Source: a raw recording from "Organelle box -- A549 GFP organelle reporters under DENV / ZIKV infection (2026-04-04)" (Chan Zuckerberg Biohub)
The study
Live A549 human lung adenocarcinoma cells, each well carrying one GFP-tagged organelle marker, were imaged in 3D every 6 h on a spinning-disk confocal under three conditions (uninfected, Dengue virus, Zika virus), in general one well each.

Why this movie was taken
It is one of nine fields of the uninfected control well (C4) for the RPL36 marker, for comparison with the infected wells; it was not chosen for any event. Two grey panels show the same field. Left: GFP-tagged RPL36, a marker for ribosomes, as the archive's maximum projection, which may not span the cells' whole depth; gamma 0.7, fixed contrast, the brightest parts can saturate. Right: label-free phase reconstructed from brightfield, one plane. Scale 0.352 µm per pixel. Only 3 frames, at 0, 6 and 12 h after the first; later frames had no cells in focus and were cut. Filming began a few hours after virus was added to the infected wells. Cells can move, divide or detach unseen between frames. There is no correction for bleaching, drift or focus. Fields of one well may overlap and are not independent replicates.

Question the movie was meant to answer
In uninfected cells, how is the RPL36 signal distributed, and do it, cell shape or cell number change over 12 h?

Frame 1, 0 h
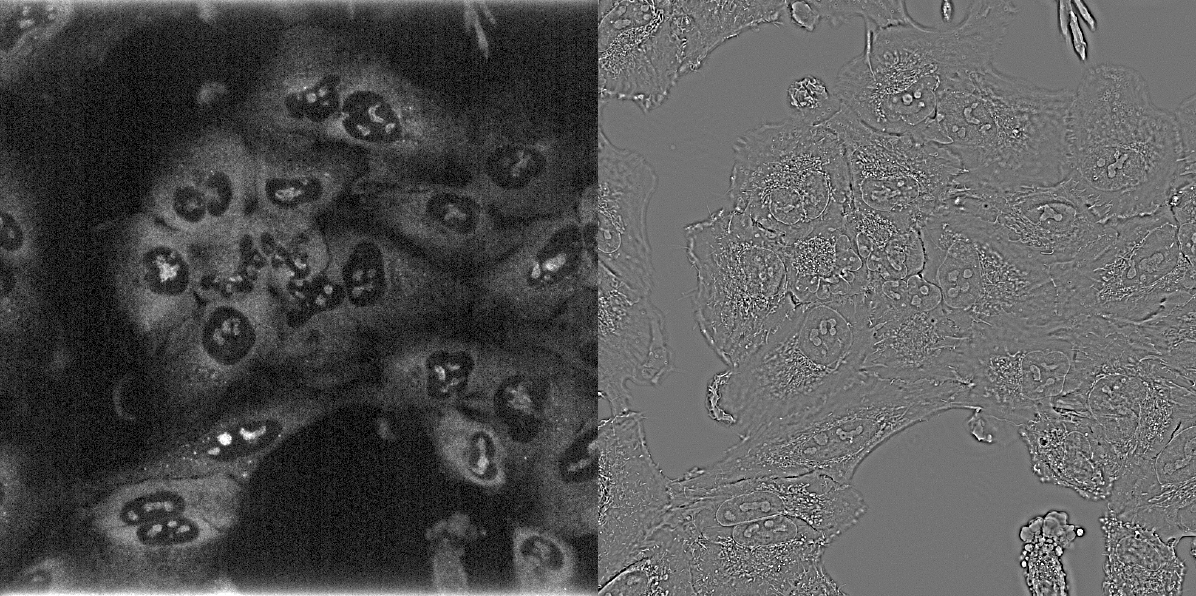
These A549 cells are making ribosomes, and GFP-tagged RPL36, a protein of the large (60S) subunit, marks both ends of that process. In general, RPL36 is made in the cytoplasm, imported into the nucleus and assembled with rRNA in the nucleolus, and the pre-60S particles then leave through nuclear pores to mature and translate. The frame fits this cycle: signal fills the cytoplasm and concentrates in irregular nucleoli, while the nucleoplasm stays dark, probably because free protein and particles in transit are scarce there. Phase shows matching dense nucleoli in flat, spread cells that form a patchy sheet with open gaps.

The cells vary. The elongated cell below the central cluster has very bright nucleoli and about ten bright cytoplasmic puncta of unknown nature; its neighbours' nucleoli are dimmer, which could reflect tagged-protein level, ribosome production or depth in the projection. Just below it two nuclei lie pressed together, but a phase-dark line runs between them toward the free edge, so they may belong to two neighbours rather than one binucleate cell. The cluster contains many small or lobed nuclear profiles, some with their own nucleoli, suggesting earlier faulty divisions. A blebbing body enters the lower gap on a granular, RPL36-containing stalk that runs out of view. With no nucleus visible, it could be the blebbing end of a motile cell or part of a dying one.

Dengue and Zika depend on host ribosomes and their assembly factors (PMC10128003), so this uninfected well shows how much the marker, shape and cell number vary without virus.

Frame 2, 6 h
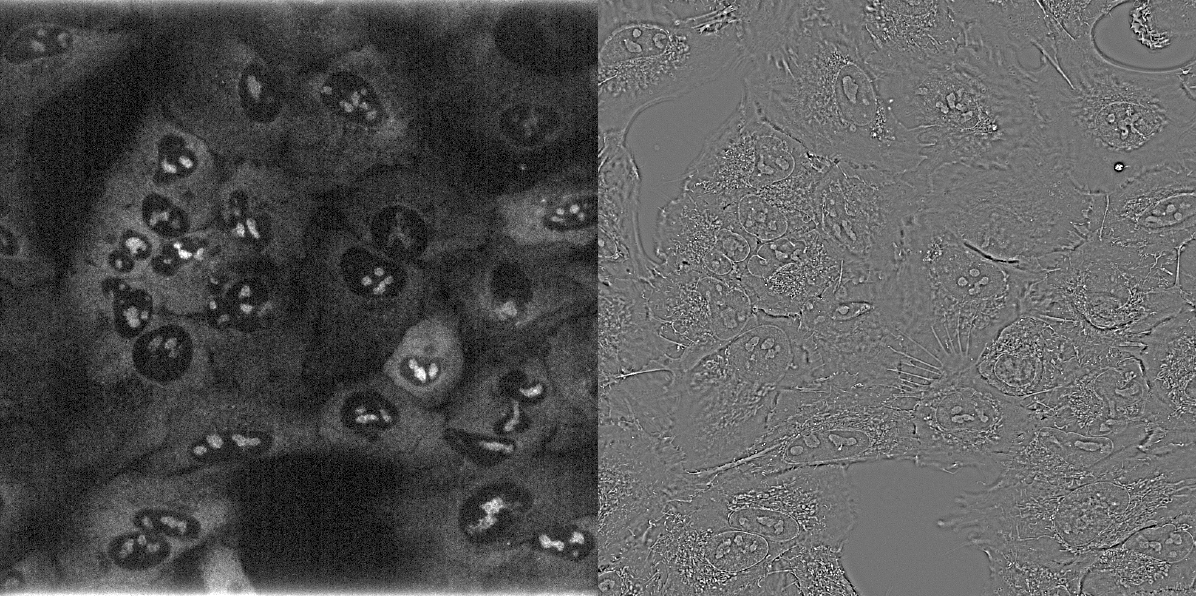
The cells are closing the gaps in their sheet by spreading and crawling, while ribosome production appears to continue. In phase, cell-free area falls from roughly a fifth of the field to about 6%: the gap beside the central cluster has narrowed, the one beyond the upper cells has almost gone, and thin ruffled fronts reach into the lower one. No mitotic cell is visible, so division need not explain this, though one could have passed unseen. A compact, sharply outlined cell now has bright cytoplasm and several nucleoli. It may be the compact cell that bordered the lower gap at 0 h, having moved about 35 µm, but a flatter cell now at that old position has the same single rod-shaped nucleolus, so either could be its continuation.

RPL36 keeps its nucleolar and cytoplasmic distribution. The elongated cell retains its row of nucleoli, but they are about half as bright and its puncta are nearly gone. Nucleoli across the field are not dimmer, so general bleaching does not explain this; sampled depth, or less tagged protein in this cell, could. The two pressed-together nuclei below it remain side by side, now with separate granular zones, which fits two neighbouring cells. The cluster's small nuclei have rearranged and many retain nucleoli, which fits surviving cells with lobed or multiple nuclei better than apoptotic fragmentation, although individual nuclei cannot be matched. The blebbing body has left its position, by crawling, retracting or detaching.

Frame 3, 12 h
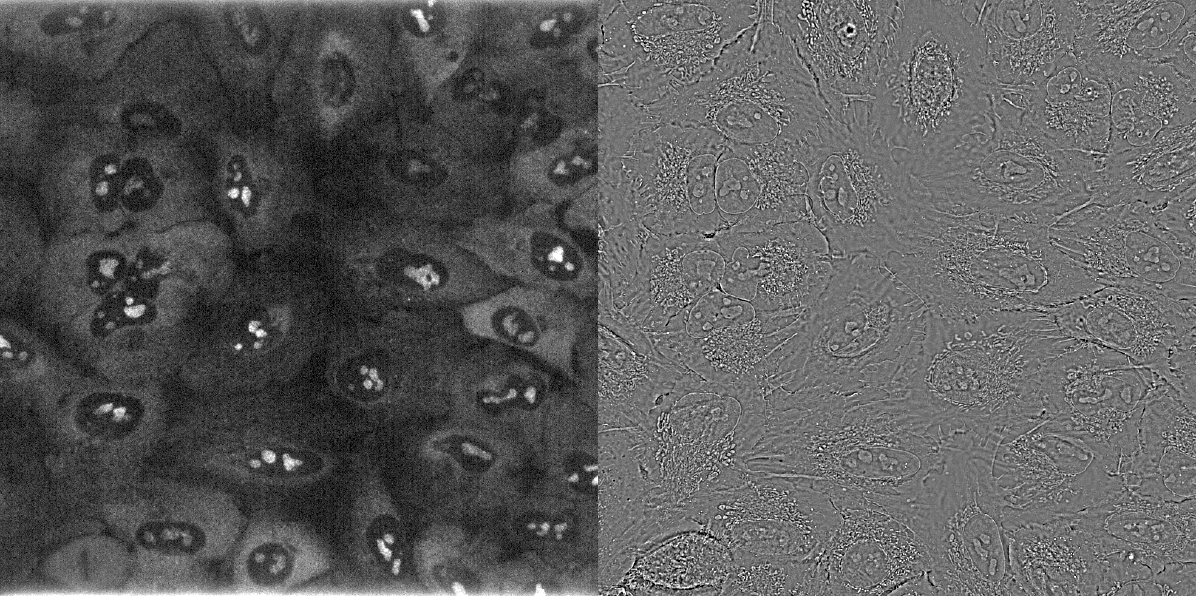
The A549 cells have closed their sheet: no cell-free area remains, and the former gaps hold spread cells. Crawling and spreading probably did most of this, though the denser packing could also include unseen divisions. A bright cell is now wedged into a polygon about 30 µm from the compact cell of 6 h. It may be that cell, but its nucleoli are fewer and dimmer, and another bright cell lay within reach, so the match is uncertain.

Ribosome assembly probably continues, since RPL36 stays in nucleoli and cytoplasm. The elongated cell can be recognised about 20 µm along: its nucleus still holds a small, a round and an irregular nucleolus in the same order as at 0 and 6 h. They have regained much of their brightness while the puncta have not returned, so the dimness at 6 h was temporary and was probably not bleaching. An indented nucleus to the right also keeps its long and compact nucleoli, as does its single-nucleolus neighbour below. Nucleolar layout can therefore persist through 12 h of interphase, even in a moving cell.

One cell near the lower left edge is probably in metaphase. It is sharply outlined in phase, and RPL36 fills it without nucleoli, except for a dark bar about 3 µm thick that fits a chromosome plate seen edge-on. In mammalian cells mitosis stops rRNA synthesis and disperses nucleoli into the cytoplasm (PMC3347620). Near the upper edge, a drawn-in cell has a granular nucleus with patchy RPL36 and no distinct nucleoli; it may be entering mitosis, or its nucleoli may lie outside the sampled depth.

The cluster still has crowded or lobed nuclei but fewer tiny ones, perhaps because lobes rounded up, cells moved apart or a different depth was sampled. The earlier paired nuclei cannot be identified.

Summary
RPL36 traces ribosomes through their life cycle. In general, the protein enters the nucleus, joins rRNA in nucleoli, and leaves in large subunits that work in the cytoplasm. At 0, 6 and 12 h these A549 cells show bright nucleoli, dark nucleoplasm and diffuse cytoplasmic signal, so this organisation is kept, although the images do not measure production rate. One elongated cell keeps the same row of three nucleoli through all three frames, although they are about half as bright at 6 h as at 0 h and brighter again at 12 h.

At 0 h the cells form a patchy sheet around open gaps, with a blebbing cell end or dying fragment in one of them. By 6 h that body has gone, cells have spread into much of the free space, and a crowded group with many small nuclei has rearranged. At 12 h the gaps are closed and more nuclei are in view. Crawling and spreading probably did most of this, with unseen divisions possible. One cell near the lower left edge is probably in metaphase, lacking nucleoli and excluding RPL36 from a bar that fits its chromosome plate.

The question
Partly. All three frames show RPL36 in nucleoli and cytoplasm, with large differences between cells. Its overall distribution does not change. Nucleoli stand out somewhat more from the cytoplasm at 6 and 12 h than at 0 h, but three other uninfected fields of the same well fluctuate without a common trend, so this is not a change in amount. There is no general fading. Cell shape changes modestly: cells stay flat as they spread into gaps and pack together, and cell-free area falls from about a fifth of the field to 6% and then to none. The other uninfected fields close their gaps too, over 24 h. More nuclei are visible at 12 h, but migration, drift and division cannot be separated. Three frames from one uninfected field cannot show what infection changes.

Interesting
1. The central group contains many small nuclear bodies at 0 and 6 h, some with RPL36 foci. They may be micronuclei carrying rDNA and forming nucleoli, or lobes of larger nuclei. Multiple nuclear profiles are clear; active nucleoli are uncertain. A similar cell appears in another uninfected field, so they do not need virus. Membrane and lamin markers, rDNA FISH and 5-ethynyluridine labelling would test this.

2. The elongated cell's nucleoli dim by about half at 6 h and brighten again by 12 h, while their layout stays the same and its cytoplasmic puncta disappear. The cell may vary its ribosome production or tagged-protein supply, or its nucleoli may have moved through the sampled depth. The identity match is good; the cause is not known. Full z-stacks at short intervals, with pre-rRNA FISH and pulse-chase labelling of tagged RPL36, would separate these.

3. Compact cells with cytoplasm about twice as bright as usual appear in each frame, but they cannot be shown to be one cell. They may be thicker, hold more ribosomes or express more tagged protein. The brightness is clear; its cause is not. A volume marker, 28S rRNA FISH and staining for an untagged ribosomal protein would tell.

